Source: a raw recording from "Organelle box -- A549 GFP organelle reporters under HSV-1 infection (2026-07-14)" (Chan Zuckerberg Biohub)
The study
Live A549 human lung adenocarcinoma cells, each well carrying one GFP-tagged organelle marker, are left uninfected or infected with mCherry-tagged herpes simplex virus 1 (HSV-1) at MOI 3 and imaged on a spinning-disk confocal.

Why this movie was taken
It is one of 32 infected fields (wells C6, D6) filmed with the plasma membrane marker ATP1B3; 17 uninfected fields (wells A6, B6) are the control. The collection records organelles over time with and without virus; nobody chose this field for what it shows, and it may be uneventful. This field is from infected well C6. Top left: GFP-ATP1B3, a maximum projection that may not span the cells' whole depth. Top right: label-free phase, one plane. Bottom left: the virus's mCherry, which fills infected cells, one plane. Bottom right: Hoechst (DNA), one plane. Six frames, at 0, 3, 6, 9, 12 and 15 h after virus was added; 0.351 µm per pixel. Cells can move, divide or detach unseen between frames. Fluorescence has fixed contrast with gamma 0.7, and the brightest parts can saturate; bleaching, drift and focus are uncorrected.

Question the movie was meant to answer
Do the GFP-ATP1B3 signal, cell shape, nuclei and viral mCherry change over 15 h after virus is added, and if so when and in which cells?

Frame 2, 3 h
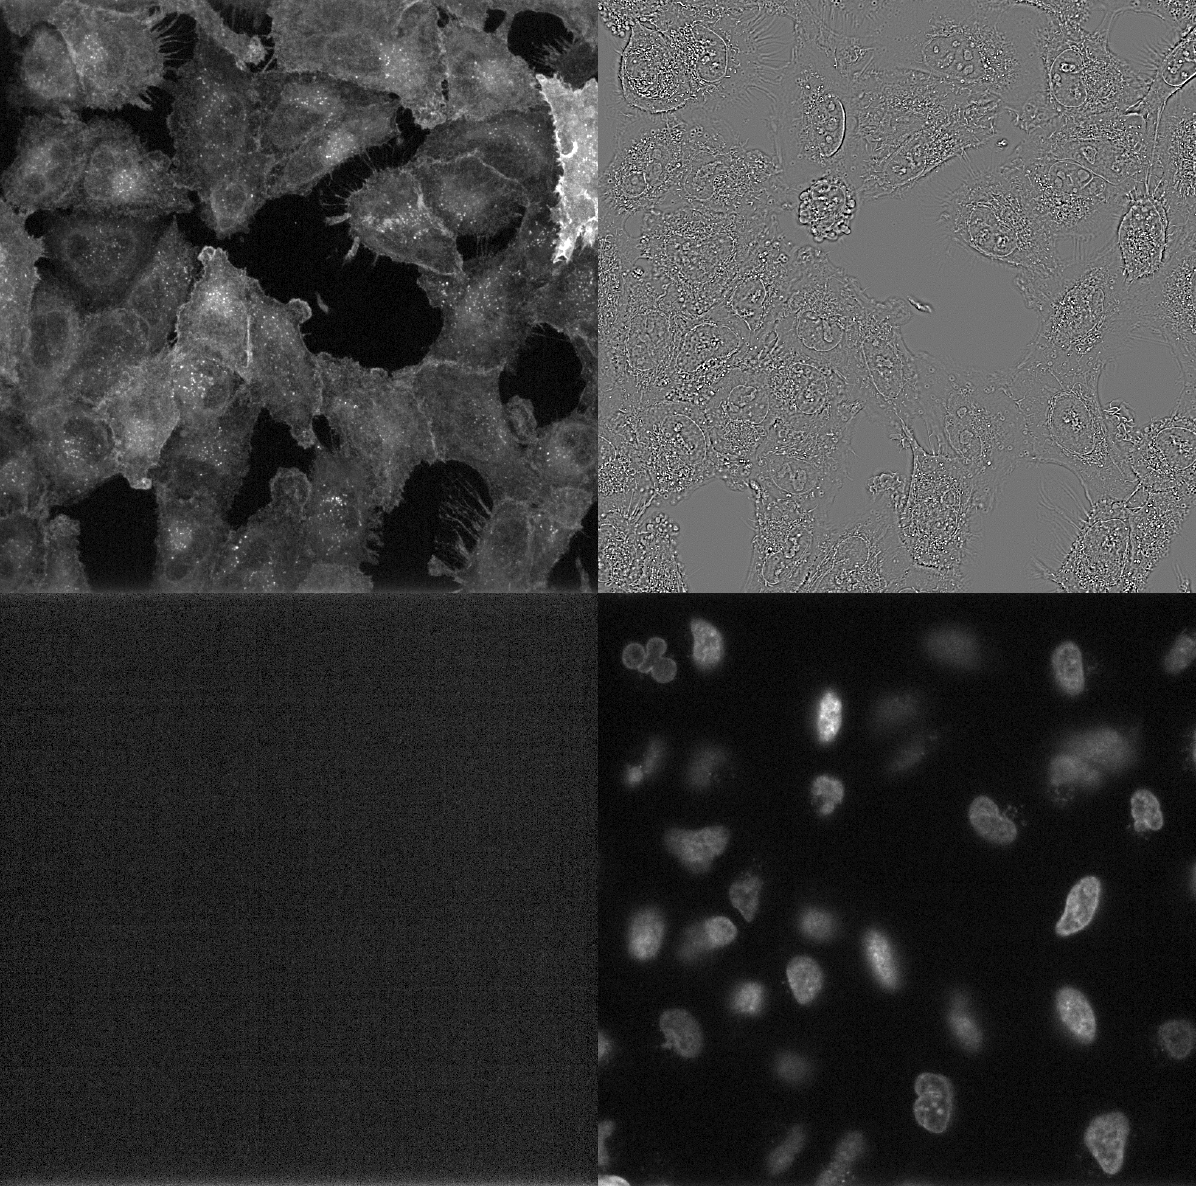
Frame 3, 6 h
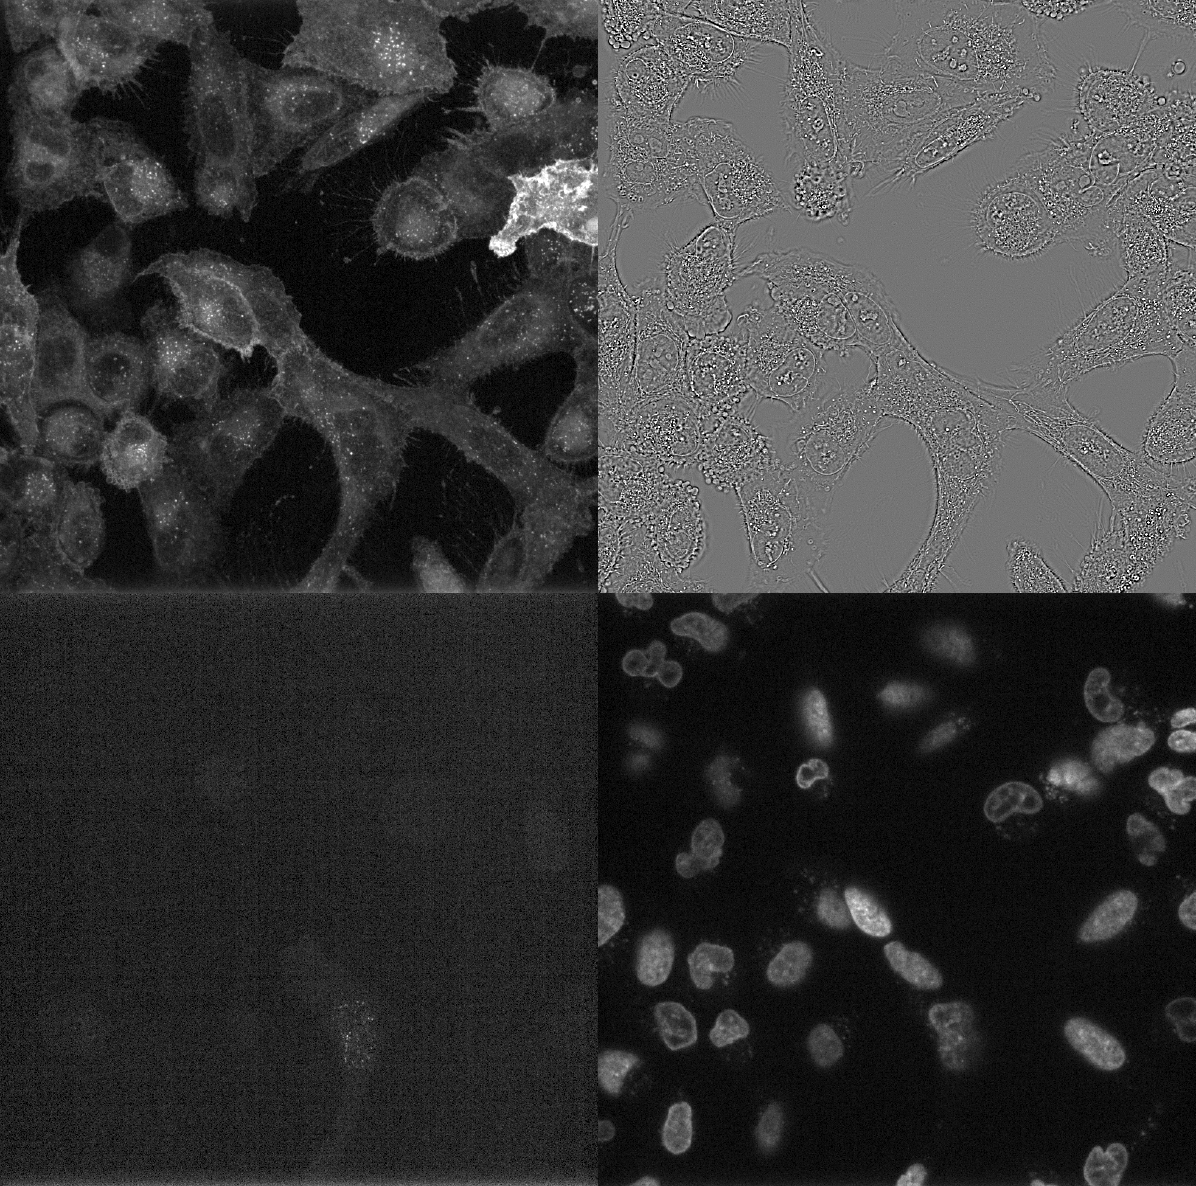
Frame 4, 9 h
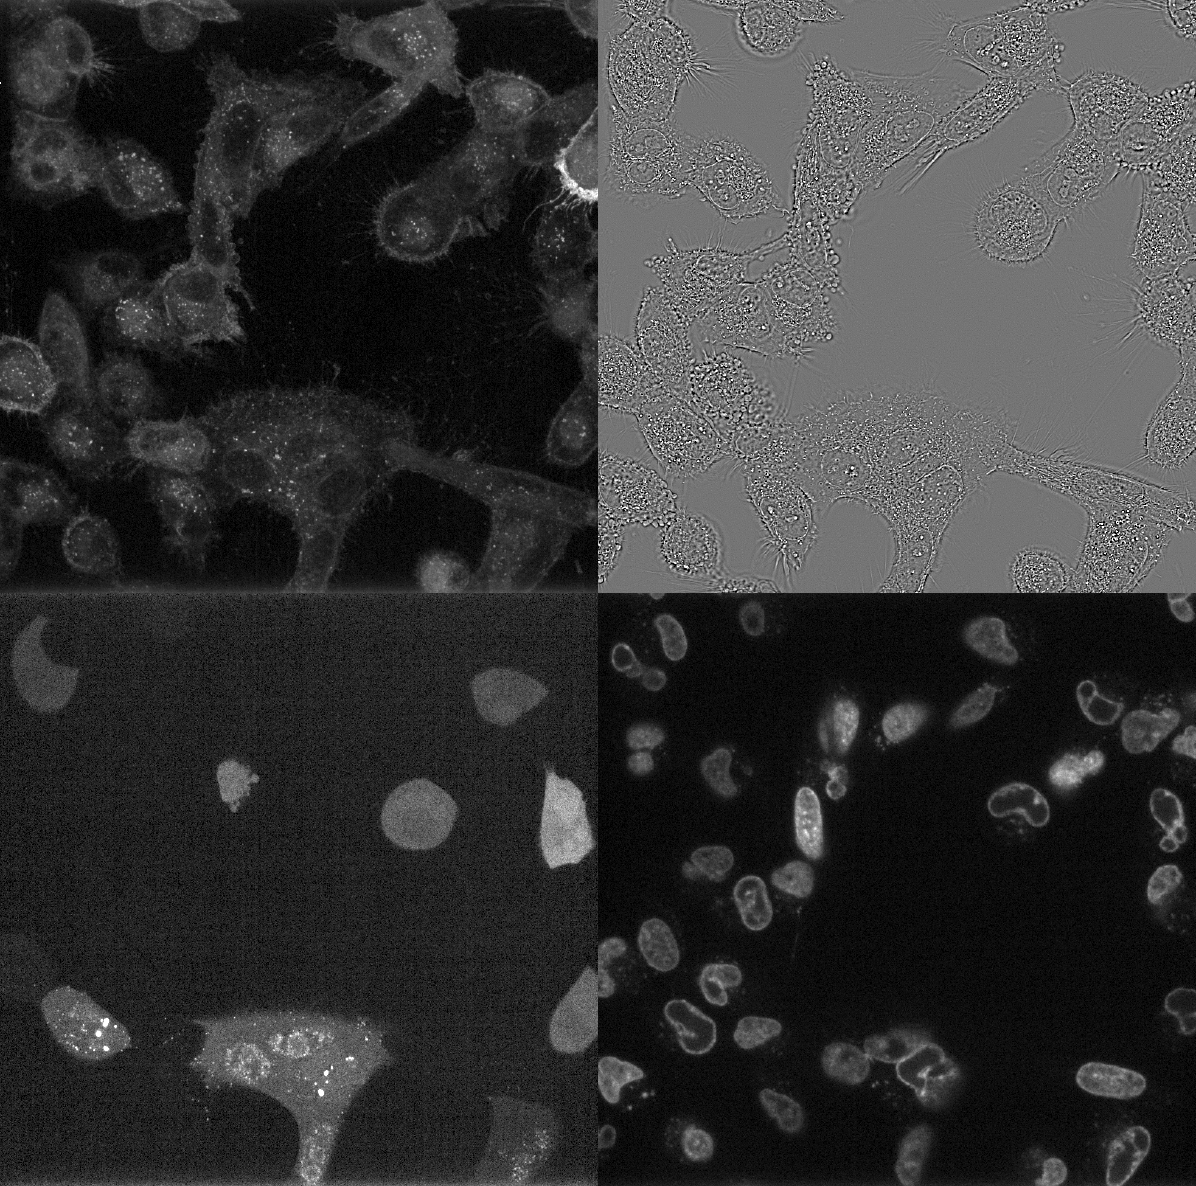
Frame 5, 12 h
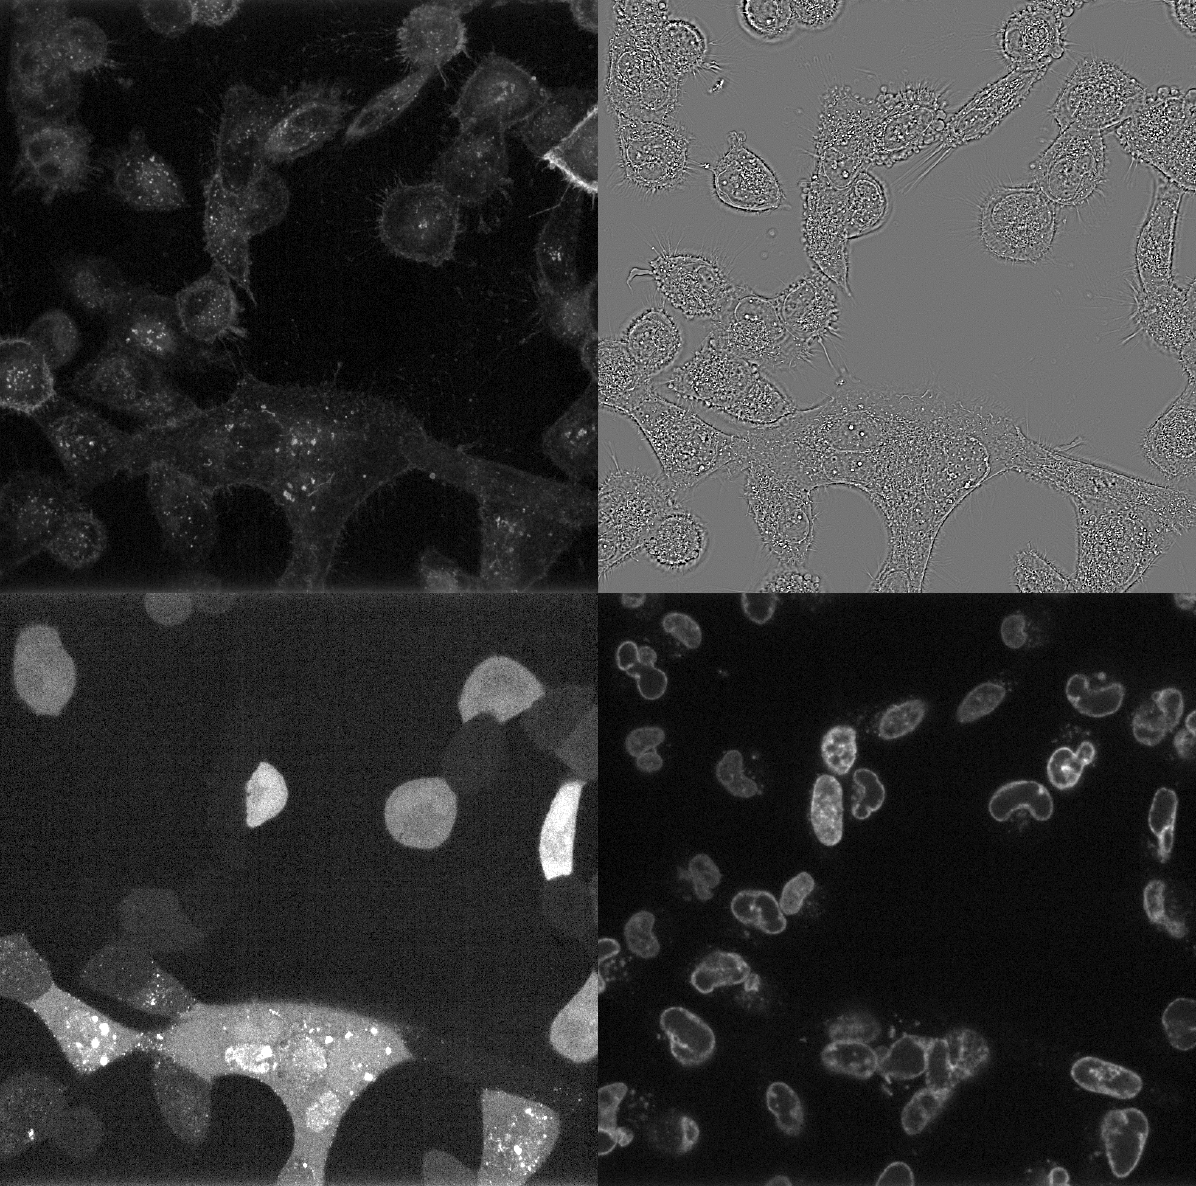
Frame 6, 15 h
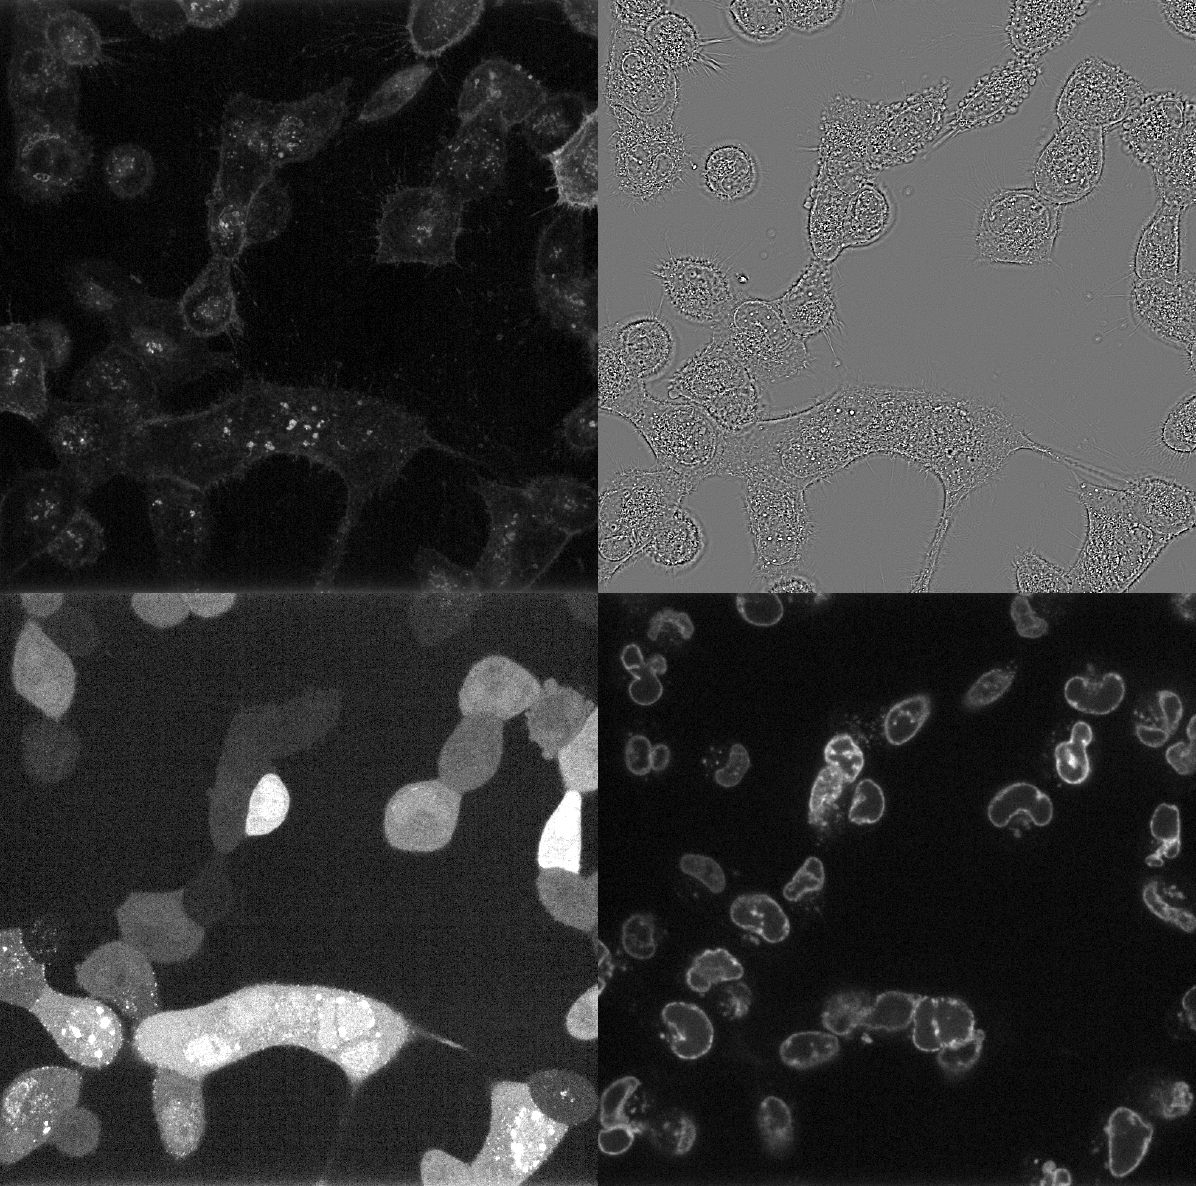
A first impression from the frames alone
Several nuclei gather in one continuous mCherry cytoplasm, which broadens and then contracts into a smooth band. Seen: one stretched positive cell at 6 h becomes a shared mCherry fill around several nuclei at 9 h and at least five at 12 h, without clear ATP1B3 borders. By 15 h it is a compact, smooth-edged band with nuclei pressed together. Known: HSV-1 glycoproteins can drive fusion, but many strains form few syncytia. Inference: local fusion followed by contraction of the fused mass. Overlap, or a cell that was already multinucleate, remains possible, and ATP1B3 is too dim late on to prove that borders are absent.

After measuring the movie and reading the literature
Herpes-infected lung cells merge into one body
In three of the four films of herpes-infected lung cancer cells that were checked, neighbouring cells that started out separate became one body with a shared interior and several nuclei, which is a known effect of this virus; the first film's claim that the body then shrinks is weakly supported.

First, what could not be tested: membrane continuity and cause. There are no z-stacks of mCherry, no junction stain, no fusion-deficient virus, and frames are 3 h apart. The contraction claim came out weak.

Herpes simplex virus makes glycoproteins that can fuse an infected cell to its neighbours. The first reader suspected this in one A549 field. Before-and-after evidence now supports it in 3 of 4 infected fields opened, one event each.

In the main field the nuclei start in separate ATP1B3-outlined cells at 0-3 h. At 6 h one neighbour still lies across a dark gap of about 17 µm, though the gap nearly closes higher up. By 9 h one mCherry fill encloses five or six nuclei. A GFP-bright cell beside it has mCherry of 4-22 against about 190-200; at 12 h that cell is gone, its place is filled and the fill holds one more nucleus. With nuclei excluded, mCherry varies at most 1.2-fold along the territory at each time, while a touching separate cell differs 2.4-fold.

In D_6_2, another well, a cell with about three nuclei (mCherry 334-381) touches an outlined cell with about four nuclei (0-14) at 12 h. At 15 h there is one column at 373-422 and the transverse GFP line is gone. A simpler ratio test of that line went the other way, confounded by vesicles. In C_6_8 two outlined single-nucleus cells at 6 h are one binucleate cell at 9 h, although the profile between them at 6 h is not fully dark. D_6_6 shows no clear event. Two controls show none, a weaker test without mCherry; multinucleate cells occur there and at 0 h.

Contraction: in-frame area is about 2320, 2630-2740 and 2220-2380 µm2 at 9, 12 and 15 h, with masks cut by the edge and by hand, while the mass lengthened and lost a leg. Its edge was smooth by 12 h. The left-hand cell is not shown to have joined.

Could the data handling produce this? GFP is a maximum projection, so it can hide or stack borders; late GFP is dim. mCherry and Hoechst are single planes, so projection cannot create the level mCherry. Gamma was undone before measuring; saturation is at most 1.2%. Nuclei out of plane make counts uncertain by about one.

The record has no paper. HSV-1 syncytia, and fusion with uninfected neighbours, are documented. This is a well-captured instance of a known effect, and a caution for single-cell segmentation of these data.

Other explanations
1. Overlapping or tightly packed cells: about 4%. Touching infected cells keep steps (2.4-fold in the main field, 1.7-fold in D_6_2), absent inside the fill. Two equally bright cells could hide a border.
2. One cell already multinucleate: about 1% as the whole explanation here, given the 0-6 h outlines. Multilobed and multinucleate cells do exist in controls and at 0 h, so single-time counts prove nothing.
3. Engulfment, or a neighbour detaching as another nucleus comes into focus: about 3%; it could explain the 9-to-12 h step alone.
4. mCherry spread through bridges without full fusion: possible for the left cell, unlikely for the main mass.
5. Fusion unrelated to the virus: not excluded by 2 control fields; no event was seen there.

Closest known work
Nearest opened: PMC12499918 (passages read). HSV-1 glycoprotein variants form syncytia; nuclei per syncytium are counted with an EGFP marker. Same: HSV-1 fusion, fluorescent virus, nuclei per syncytium. Different: Vero and fibroblast cultures and selected variants; no before-and-after tracking in the passages read.
PMC13556964 (passages read): review; syncytium-forming HSV-1 fuses infected cells with adjacent uninfected cells through gB, gH/gL and gK/UL20; wild type forms extensive syncytia under salubrinal.
PMC10019087 (passages read): 2 of 11 HSV-1 strains gave partly or fully syncytial plaques in Vero cells at 72 h.
PMC6931088 (passages read): certain HSV strains form syncytia; fusogenicity normally low.
PMC9230972 (opened): circulating HSV-1 strains; nothing on syncytia beyond a reference title in the passages returned.
PMC10892784 and PMC8472851 (abstracts only): HSV-1 fusion proteins.
Left as new: only the setting (A549, ATP1B3 marker, before-and-after frames). The process is known.

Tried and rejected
Global thresholding merged the territory with neighbours at 12 and 15 h, so cuts were placed by hand and areas are approximate. Absence of GFP borders was not used alone, because ATP1B3 dims in the infected fields. A strip-ratio test of the D_6_2 GFP junction went the wrong way (1.33 at 12 h, 2.02 at 15 h), confounded by bright vesicles; row-median profiles and images were used instead. Multinucleate counts were not used as a fusion score, since multilobed nuclei are common at 0 h. Fusion of the left-hand cell was not established. D_6_6 showed no clear event.

